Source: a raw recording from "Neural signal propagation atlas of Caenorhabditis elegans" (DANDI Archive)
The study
The authors activate single head neurons of C. elegans one at a time with light while imaging calcium across the head, to measure how activity passes between neurons and compare this with the anatomical wiring.

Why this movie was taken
It is one short excerpt of one of many recordings collected for the atlas, not chosen for what it shows. Worm 112 is an immobilized, awake young adult, wild-type background (AML462), with nuclear GCaMP6s (brighter when calcium rises) and the light-activated actuator GUR-3/PRDX-2 throughout its neurons. Left: fluorescence; small spots are neuronal nuclei, much larger blobs probably are not neurons. Right: change from the first 7 s, orange up, blue down, saturating at +/-100%, each frame averaged with the one before. Frames are maximum projections of about 25 planes, so depth is lost; 2 volumes/s, 0 to 58.49 s, 118 frames. Two-photon pulses: URXR at 7.2 to 7.7 s (32% from left, 67% from top of each panel) and an unidentified neuron at 38.0 to 38.5 s (33%, 56%). A ring marks the aim from 3 s before each pulse, red during it. A flash only during a pulse may be laser artefact. Motion and bleaching are uncorrected; movement gives paired orange and blue edges. Scale not recorded; orientation may be rotated or mirrored.

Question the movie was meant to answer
Does calcium change in the targeted neuron or in others after each pulse, and if so where, when and in which direction?

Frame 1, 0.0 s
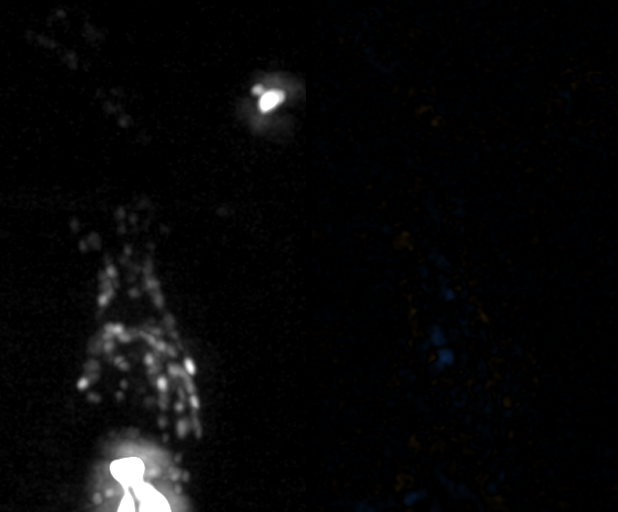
The system is the head nervous system of a living *C. elegans*: sensory neurons, interneurons and motor neurons packed in ganglia around the pharynx and nerve ring. GCaMP6s sits in their nuclei, so each cell body reports its calcium, while the neurites, where the neurons signal to each other through synapses, gap junctions and released peptides, stay dark. The nuclei form two rows that narrow toward what is probably the nose, then a denser arch and flanking groups that are likely the ganglia around the nerve ring. The large saturated bodies are probably not neurons.

The experiment will drive URXR, a sensory neuron known to signal oxygen tonically and to be electrically coupled to the hub neuron RMG. Light on GUR-3/PRDX-2 should depolarize it and let calcium in; the test is whether other neurons follow. Nuclear calcium and GCaMP6s lag behind voltage, so responses should build over seconds.

No stimulus has been given yet, and the network is near rest. Most nuclei lie close to their 7 s average, with brightness differences partly reflecting reporter expression. A few nuclei near the midline sit modestly below it, so they will probably brighten before the pulse, through spontaneous activity or slight movement. Later changes must be judged against this drift.

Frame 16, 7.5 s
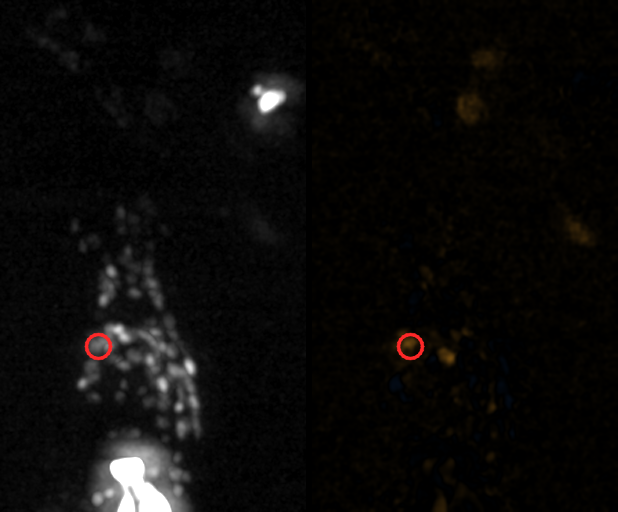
URXR is now receiving its light pulse, and GUR-3/PRDX-2 should be starting to depolarize it. Its site brightens, but this is not yet evidence of calcium entry: the glow is diffuse, the background rises across the whole field in the same volume, as stray laser light would do, and nuclear GCaMP6s would have had little time to respond. A rise that persists and grows after the pulse would be the real test. Two faint patches far from the ganglia also brighten, but they had already begun by 7.0 s, so the laser did not start them; they are probably non-neuronal material drifting into view.

The clearest physiological change also began before the pulse. A neuron near the midline, beside the arch of nuclei, climbs steadily from below its average to above it and was already elevated at 6 s. This supports the earlier expectation of a drift upward and probably reflects spontaneous calcium accumulation, so URXR cannot have started it. A nucleus on the flank behind URXR slides the opposite way, through falling calcium, bleaching or slight movement. The network therefore enters the stimulus already changing, and these two cells are poor candidates for an evoked response.

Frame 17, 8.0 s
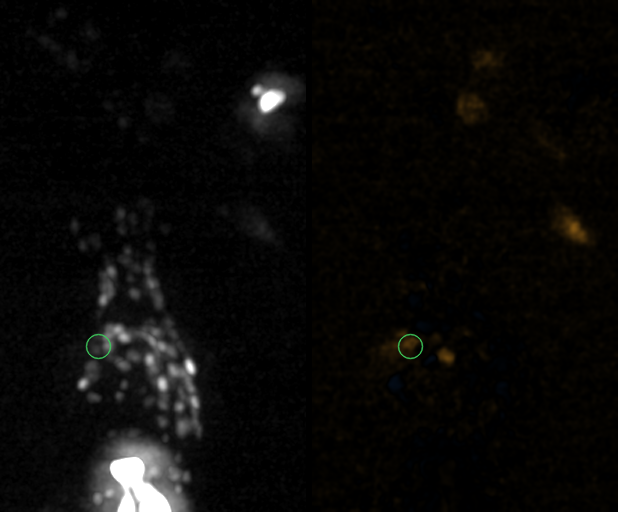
URXR's light pulse has just ended, and the neuron does not yet show a calcium rise. In this volume its fluorescence is back at the pre-pulse level, so the glow that filled the target site during the pulse was probably almost all laser light; the weak haze left in the change signal is carried over from the previous volume by averaging. GUR-3/PRDX-2 may already have depolarized URXR, but calcium must still build up in the nucleus and bind GCaMP6s.

No new neuron clearly joins in. The midline neuron stays elevated and the flank nucleus stays low, continuing their drifts from before the pulse.

The faint patches far from the ganglia persist, and another, lateral to the head, strengthens although the laser is off. Drifting or slowly changing non-neuronal material explains this better than stray light.

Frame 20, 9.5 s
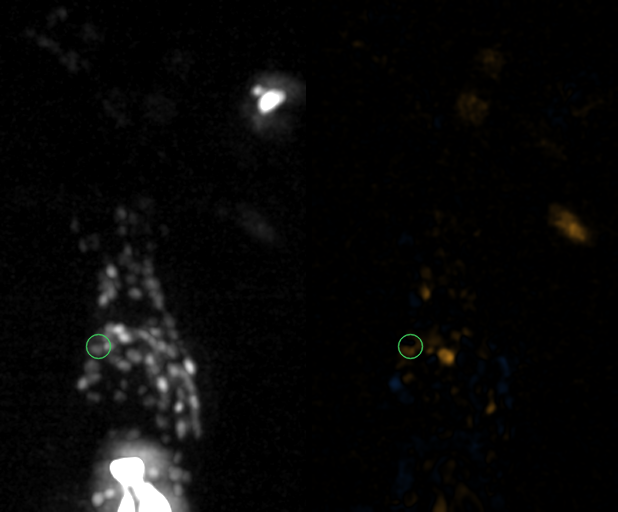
URXR's calcium probably begins to rise now, about 2 s after its pulse. Its site was flat at 8.0 and 8.5 s, as expected once the laser light was gone, and at 9.5 s a compact area on the rear side of the target jumps to nearly twice its pre-pulse fluorescence, far beyond that cell's resting scatter. The change signal, averaged with the volume before, shows only a weak, partial brightening. One volume is not enough to prove calcium entry, so the rise must hold and grow.

The head tissue may be shifting slightly at the same time. A nucleus in the anterior row and another in the far flank group brighten from about 9.0 s, but both sit beside dimmer edges, and similar pairs appear through the ganglia, so I would not yet call them followers of URXR.

The midline neuron stays elevated and brightens a little more, continuing its pre-pulse rise. The large patch lateral to the head also stays raised, which a brief flash cannot explain; it is probably non-neuronal tissue that has moved or slowly changed.

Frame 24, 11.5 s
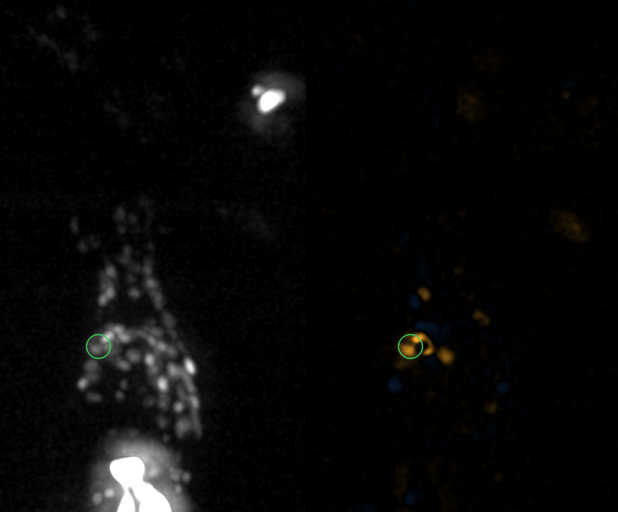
URXR now shows the delayed calcium rise. Its target site brightens step by step from 9.5 to 11.5 s, long after the laser stopped, reaching well over twice its resting fluorescence. Calcium must reach the nucleus and bind GCaMP6s, but the actuator itself need not be slow: in the pharyngeal I2 neurons, where GUR-3 and PRDX-2 mediate the light response, it is almost instantaneous (PMC9521893). How quickly they act in URXR is unknown.

A second nucleus, touching URXR on its anterior midline side, lights up at least as strikingly. It hesitates until about 10.5 s, then rises to about two and a half times its resting fluorescence by 11.5 s, with a thin bright rim trailing behind it around an unchanged nucleus. Starting about a second after URXR, it could be driven by it, or catch part of the light directly; it lies so close to the aim that the two cells' identities could even be exchanged.

Next to it, an arch nucleus starts to dim, and a nucleus in the opposite row brightens from 11.0 s, a tentative late follower. The midline neuron remains elevated without a clear further rise, as expected if URXR does not drive it. The lateral patch fades, so its earlier change was not a lasting shift.

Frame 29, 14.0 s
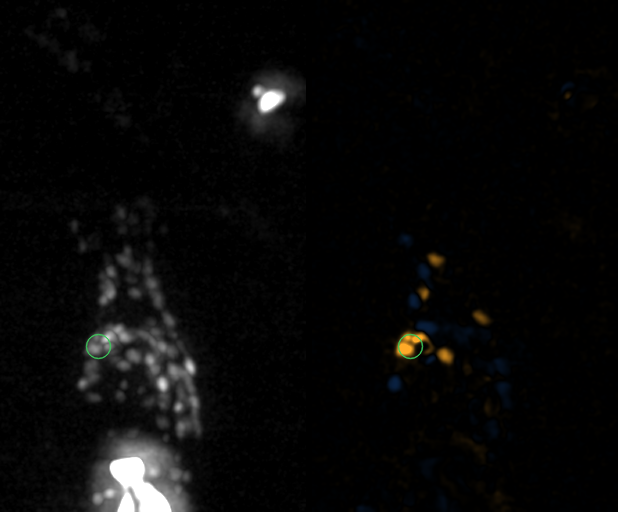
URXR's calcium is still climbing more than 6 s after its brief pulse, so a delayed, sustained response is now well supported. Its core passes the +100% display limit at about 13 s, and by 14.0 s its fluorescence is roughly three times the resting level. GUR-3/PRDX-2 signalling may outlast the light, and URX is known from other work to hold tonic, non-adapting responses to oxygen (PMC4440410). The neighbour on its anterior midline side has already levelled off at about two and a half times its own resting level since about 12 s, so two adjoining cells, not one, are now active here.

The nucleus in the opposite row becomes a stronger candidate follower: it brightens gradually and holds, without an obvious dim partner. A more anterior nucleus emerges at 13.0 s and strengthens, but its neighbour dims alongside it, so local movement remains possible.

The arch nucleus beside URXR's neighbour has lost about a third of its fluorescence, and the far flank dims weakly. Inhibition is possible, but bleaching or tissue shift could contribute. The midline neuron stays high, brightening slightly.

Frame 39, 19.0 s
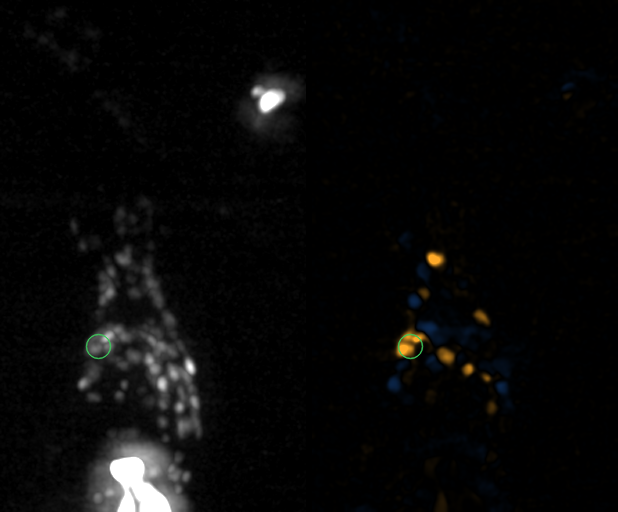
URXR has passed its peak. It is still strongly active, and the change signal stays at its display limit until about 18 s, but the fluorescence underneath has been falling since about 14 to 15 s and by 19 s has lost about a quarter of its rise. The apparent plateau is therefore a display ceiling rather than steady calcium. The adjoining neighbour also declines, more slowly. A response still this high more than 10 s after a half-second pulse fits continuing GUR-3/PRDX-2 signalling or URX's own tonic calcium entry.

The anterior nucleus climbs throughout the interval, passing the display limit at about 16.5 s and reaching about four times its resting fluorescence by 19 s, while its dim neighbour barely changes. That makes my earlier movement explanation unlikely: this is probably a real calcium rise and now the strongest distant candidate follower. Between the midline neuron and the far flank, one nucleus emerges at 15 s and strengthens unevenly, with a smaller one joining by 16.5 s. Slow recruitment through intermediate neurons or peptides could explain these late onsets, but so could spontaneous activity after a single pulse.

The opposite-row nucleus holds steady. The arch nucleus beside URXR's neighbour has fallen to about half its starting fluorescence, too much for bleaching alone; falling calcium or tissue shift remains possible.

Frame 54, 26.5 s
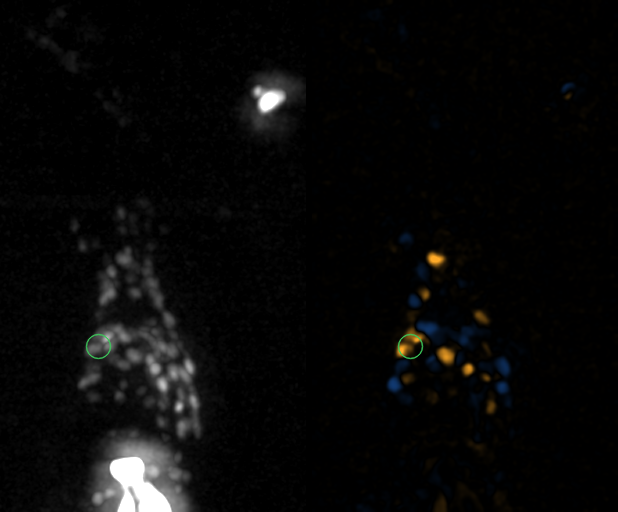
URXR continues to recover: calcium removal probably outpaces entry as GUR-3/PRDX-2 signalling wanes. Its core drops most visibly between about 21.5 and 25 s and by 26.5 s keeps about half of its peak rise. The neighbour on its anterior midline side fades more slowly and still keeps about two thirds of its own, so the two adjoining cells clear calcium at different rates.

The distant candidate followers do not share this decay. The anterior nucleus stays at the display limit, the opposite-row nucleus weakens only slightly, and the nucleus between the midline neuron and far flank holds. They may sustain their own calcium once recruited, or belong to spontaneous activity unrelated to URXR.

In the far flank, one nucleus dims progressively from about 20 s, losing over a third of its fluorescence, against less than a tenth for the typical nucleus, so its calcium is probably dropping. Becoming clear over 12 s after the pulse, this could be indirect inhibition or a network state change. A small brightening behind URXR borders the dim flank nucleus, which suggests movement.

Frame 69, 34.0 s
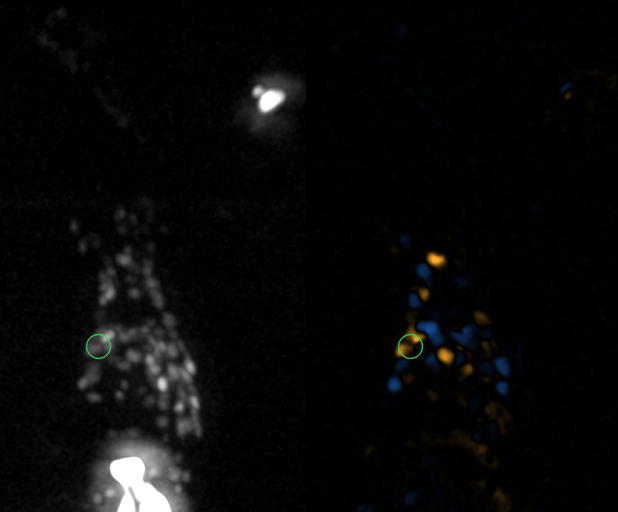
URXR continues to recover slowly. Its core keeps about a third of its peak rise at 34 s and has not returned to baseline, so some calcium entry probably persists more than 26 s after the pulse. The neighbour on its anterior midline side now outlasts it, holding steady at about twice its resting fluorescence.

Two candidate followers now decline as well, which revises my earlier view that they do not share URXR's decay: the nucleus between the midline neuron and far flank dims clearly, and the opposite-row nucleus fades more gently. A waning drive from URXR could explain this, but so could independent spontaneous activity. The anterior nucleus stays near the display limit and the midline neuron remains high.

Dimming deepens in the arch and in the nucleus just behind the anterior one, while the far flank stays low. The most affected arch nucleus has lost about 70% of its starting fluorescence when the typical nucleus has lost less than a tenth, so bleaching cannot be the main cause. Falling calcium is more likely, although a shift in depth could contribute. The second pulse will therefore meet a network not back at its starting state.

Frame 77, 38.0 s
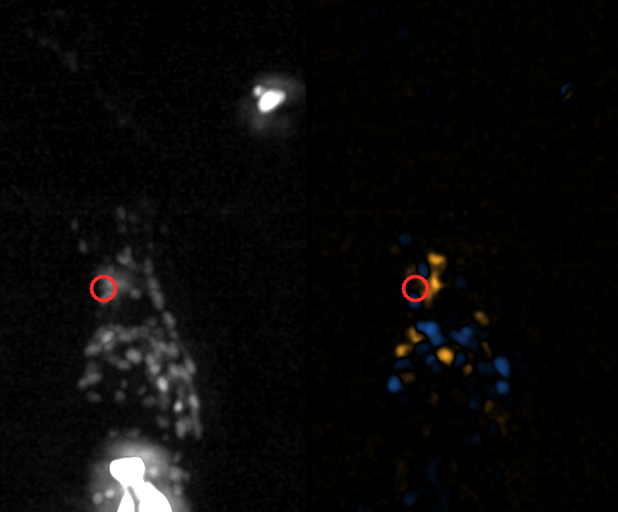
The second neuron is now receiving its light pulse, so GUR-3/PRDX-2 should be starting to depolarize it, but a calcium response cannot yet be claimed. An elongated brightening appears abruptly beyond the target on its midline side, centred well outside the ring, while the target's centre hardly changes. The raw fluorescence also turns hazy across several neighbouring nuclei. Such a sudden, off-centre glow is probably mostly laser light, as at URXR's pulse; calcium entry there took about 2 s to show.

Before the pulse, the target already had a weak bright edge beside a dim one, suggesting slight tissue shift, so small later changes here will need care.

URXR's recovery has largely stalled, with about a third of its peak rise still present rather than a return to baseline; its neighbour keeps about half. The anterior nucleus weakens by 36 s and partly recovers by 37.5 s, its first sign of leaving its plateau. The opposite-row nucleus has stopped declining and recovers slightly from about 36 s, before this pulse. The midline neuron stays high, and the arch and far flank stay low. This uneven state is the baseline for the second test.

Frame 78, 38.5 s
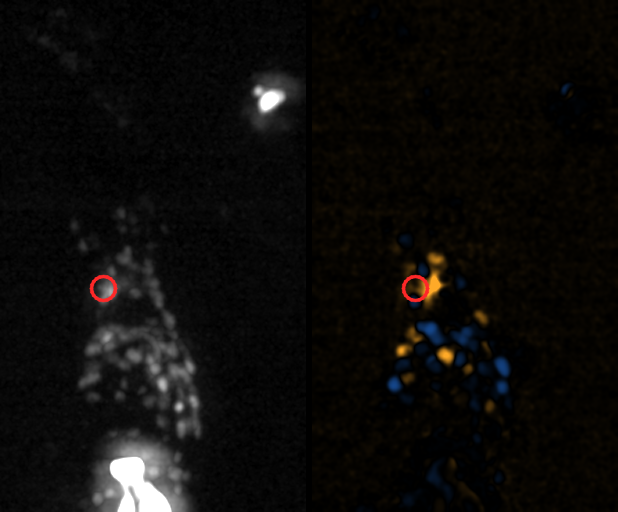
The second target's light pulse is ending, so GUR-3/PRDX-2 should now be active there, but the frame does not yet separate a calcium response from laser light. In this volume the raw glow no longer peaks beyond the target: it now fills the midline half of the target itself, while only a remnant stays where it was half a second ago. The larger bright area in the change signal is the sum of the two volumes. The background brightens across the whole field at the same time, more than at 38.0 s, which favours scattered light. A glow that jumps position between volumes is hard to explain by calcium in one cell.

This pulse spans two volumes, whereas URXR's spanned one, so the longer-lasting glow does not by itself suggest a faster calcium response here. Only persistence over the next second or two would support one.

No distant neuron clearly joins in. The midline neuron stays high, the arch and far flank stay low, and the cells at URXR's site are little changed. The network's pre-pulse pattern is thus intact, as expected if any spread takes seconds to reach nuclear calcium.

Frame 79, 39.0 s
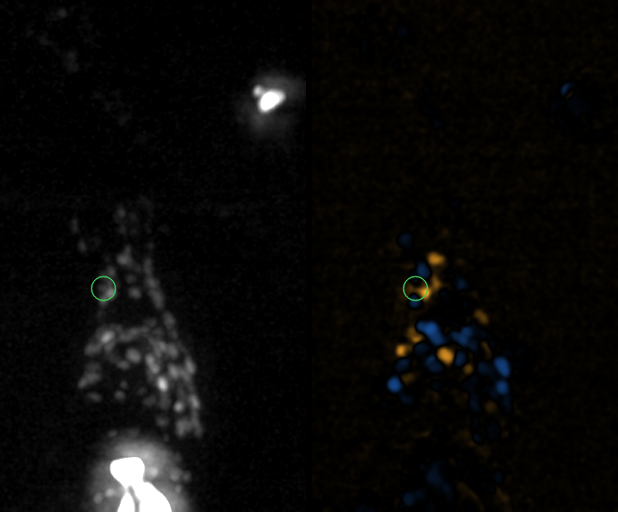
The second target's light pulse is over, and the glow at and beside it disappears within one volume, far faster than GCaMP6s usually loses calcium. The raw haze and the raised background clear too, so neighbouring nuclei are distinct again. Laser light therefore probably accounts for nearly all of that glow.

A compact bright spot remains in the change signal at the target's midline-rear edge, with a fainter one beside it, while the target's centre stays near baseline. Each change frame includes the previous volume, in which light fell on the target's midline half, and a weak bright edge was already there before the pulse; together these explain the spot without early calcium entry.

No distant neuron clearly responds: the anterior nucleus and midline neuron stay elevated, and the arch and far flank stay low. GUR-3/PRDX-2 may be active, but URXR's response took about 2 s to appear.

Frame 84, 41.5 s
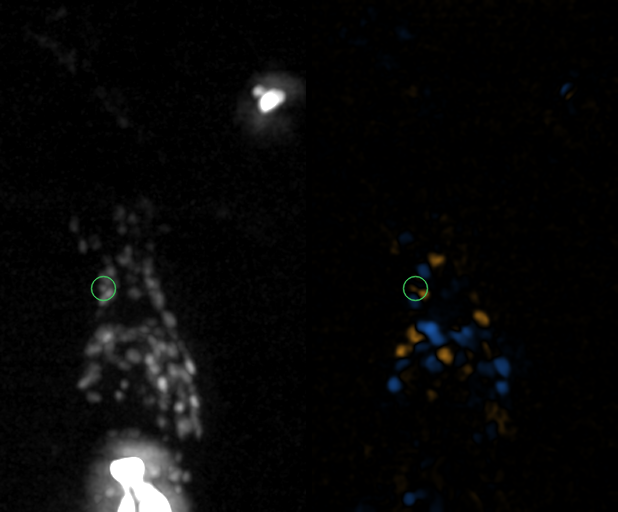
The second targeted neuron shows no clear calcium rise up to 3 s after its pulse. The glow around it and across the background is gone, confirming that laser light dominated it. What remains is a small, fairly steady bright spot at the target's midline-rear edge, like the bright edge seen before the pulse. A response may still be coming, since URXR's also took seconds to build, or this cell may be weakly driven or missed by the aim.

The anterior nucleus is leaving its high state: its rise above rest shrinks from about 160% at 39.5 s to about 100% at 41.5 s, continuing a decline that began by 36 s, before the pulse. Spontaneous termination explains this more simply than inhibition by the target. The opposite-row nucleus is slightly brighter at 41.5 s, but it had already stopped declining and recovered a little from about 36 s, so this small change cannot yet be credited to the second target.

Irregular weak brightening appears at the rear of the far flank from 40 s; it spans several nuclei, which fits tissue shift better than one cell's response. The midline neuron stays high and the arch stays low.

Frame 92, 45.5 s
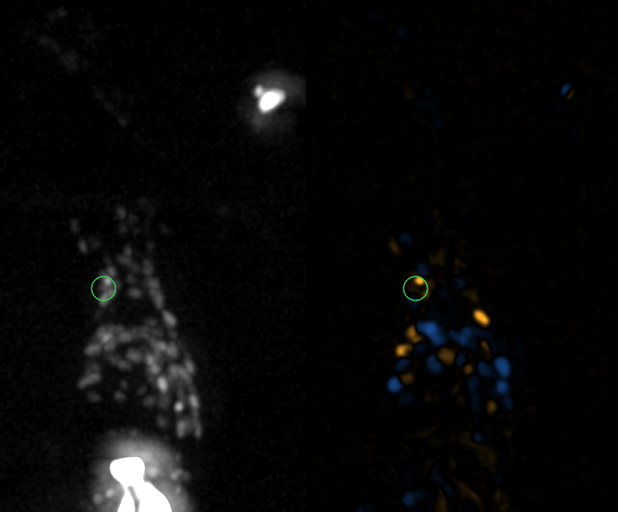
A cell at the second target's site is probably beginning a calcium rise, about 4 s after the pulse. A compact spot at the target's anterior-midline edge starts to brighten at about 42 s and by 45.5 s reaches about two and a half times its resting fluorescence, while the older spot at the midline-rear edge fades. I would not treat the two as one continuous response. This slow build-up fits delayed GUR-3/PRDX-2 activation, but the spot is off-centre, so the target, a neighbour or slight movement could produce it. Faint edges around the large rear bodies by 45 s also suggest some tissue shift.

The opposite-row nucleus jumps at the same time: between 41.5 and 42.5 s it rises to about three times its resting level, dips near 44 s and peaks again at 45.5 s. It also rose about 4 s after URXR's pulse, so it is a candidate follower of both. Yet it peaks before the spot is well developed and was fluctuating before the pulse, so drive from the spot's cell is not established.

The anterior nucleus falls close to baseline by 45 s, and the midline neuron loses about half of its elevation. Inhibition or spontaneous decay could explain both. URXR and its neighbour remain raised.

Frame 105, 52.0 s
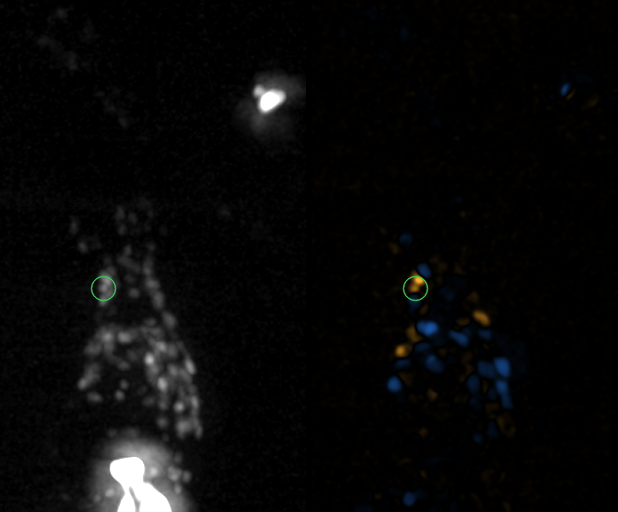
A cell at the second target's site now probably holds a sustained calcium rise. The spot at the target's anterior-midline edge persists through 52 s, about 14 s after the pulse, and from 46.5 s the brightening extends inward toward the target's centre and strengthens there. This delayed, lasting course resembles URXR's, though it does not reach the same height, and favours GUR-3/PRDX-2 activation of the target or a close neighbour. A dim patch just anterior to the spot deepens over the same period, so local tissue shift may still contribute.

The opposite-row nucleus declines from 46.5 s, so calcium is probably being cleared. It falls while the target's site stays bright, which argues against steady drive from the target, though not against a brief one.

The midline neuron drops to near baseline by about 49 s, ending an elevation that predated both pulses. Spontaneous decay or indirect inhibition could explain this. At URXR's site the core and its lateral edge stay raised, while the neighbour on its anterior midline side has decayed to about a quarter of its peak. One arch nucleus begins to regain brightness; the arch nucleus beside it and the far flank remain low.

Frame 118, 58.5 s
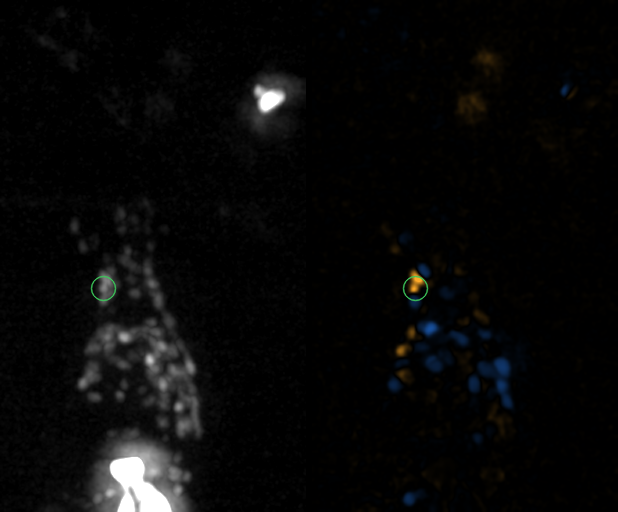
The second target's site still holds raised calcium about 20 s after its pulse, and its signal is firmer than before. The brightening strengthens around the target's centre by 55 s and stays there, joined to the earlier anterior-midline spot, so continuing GUR-3/PRDX-2 signalling in the target or a close neighbour is likely. Dim patches border it anteriorly and at the rear, so slight tissue shift may add to it.

The opposite-row nucleus fades further, mostly after 54 s, which again argues against sustained drive from the target. URXR's core and lateral edge stay modestly raised, but the neighbour beside it has now returned close to its resting level, about 50 s after URXR's pulse.

The quiet cells no longer move together. One arch nucleus has recovered almost to its starting brightness, and the flank nucleus behind URXR partly recovers, while the adjacent arch nucleus and the far flank stay low. Bleaching cannot reverse, so the recovering cells probably regain calcium, unless they shift in depth. No distant neuron shows a new response above its starting level in this interval; one trial cannot exclude spread.

Faint patches far from the ganglia reappear by 58.5 s without any pulse, as expected of drifting non-neuronal material.

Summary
The worm's head neurons form a network that is active on its own, and GUR-3/PRDX-2 lets light depolarize one neuron within it. Nuclear GCaMP6s reports the calcium that follows. Before any pulse, a midline neuron was already rising and a flank nucleus falling. During each pulse (7.5 s; 38.0 to 38.5 s) the glow at the target was probably mostly laser light, since it vanished within one volume. URXR's site then brightened from 9.5 s, peaked at over three times its resting fluorescence at about 14 s and decayed slowly, keeping about a third of its rise at 38 s; its flat top is a display limit. A neuron touching it rose from about 10.5 s to about two and a half times its resting level. An anterior nucleus and an opposite-row nucleus also rose, while parts of the arch and far flank dimmed. After the second pulse, a rise emerged at the target's edge from 42 s, reached its centre and persisted to 58.5 s, and the opposite-row nucleus jumped to about three times its resting level by 42.5 s. The anterior nucleus returned close to baseline by 45 s and the midline neuron by 49 s, so the network never reset between tests.

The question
The movie answers this partly. Calcium probably rose at both targeted sites: URXR's about 2 s after its pulse (9.5 to 14 s; see 11.5 s), and the second target's after about 4 s (42 to 58.5 s). Two adjoining cells responded at URXR's site, and which cell responded at the second is uncertain. Spread is possible but unproven. After URXR's pulse, the touching neuron rose about a second later than URXR, the opposite-row nucleus from 11 s and the anterior nucleus from 13 s, while an arch nucleus dimmed from about 10 s and a far-flank nucleus mainly from 20 s (pattern at 34 s). The opposite-row nucleus rose about 4 s after each pulse, making it the best distant candidate, but it was fluctuating before the second pulse. With one pulse each, ongoing spontaneous changes and uncorrected motion in depth, cause cannot be assigned.

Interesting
1. Half-second pulses were followed by delayed calcium rises lasting more than 10 s at both sites. In two other worms of this dataset, pulses aimed at URXL were also followed by delayed rises held for over 15 s, so this is not peculiar to this animal. In pharyngeal I2 neurons, light responses that need GUR-3 and PRDX-2 can start almost at once (PMC9521893), so the delay and duration may lie in the cells or the nuclear reporter as much as in the actuator. I am fairly sure of the time course at URXR's site, less so at the second. Pulses of different lengths, or a faster actuator in URXR, would test this.

2. The anterior nucleus reached about four times its resting fluorescence by 19 s, stayed high until about 35 s while URXR's site was fading, then fell in steps to near baseline by 45 s, starting before the second pulse. It may hold an active state once recruited, or be switching spontaneously. I am fairly sure of the calcium change, but doubtful of any link to URXR. Repeated and sham pulses, with cell identification, would test it.

3. One arch nucleus lost about three quarters of its fluorescence and a far-flank nucleus more than half, while the typical nucleus lost under a fifth; another arch nucleus dimmed and then recovered. Bleaching alone cannot explain this. It could be inhibition or a network state change, with moderate confidence that calcium fell, since movement in depth could contribute. Recording with a calcium-insensitive red nuclear marker, with and without pulses, would separate these.

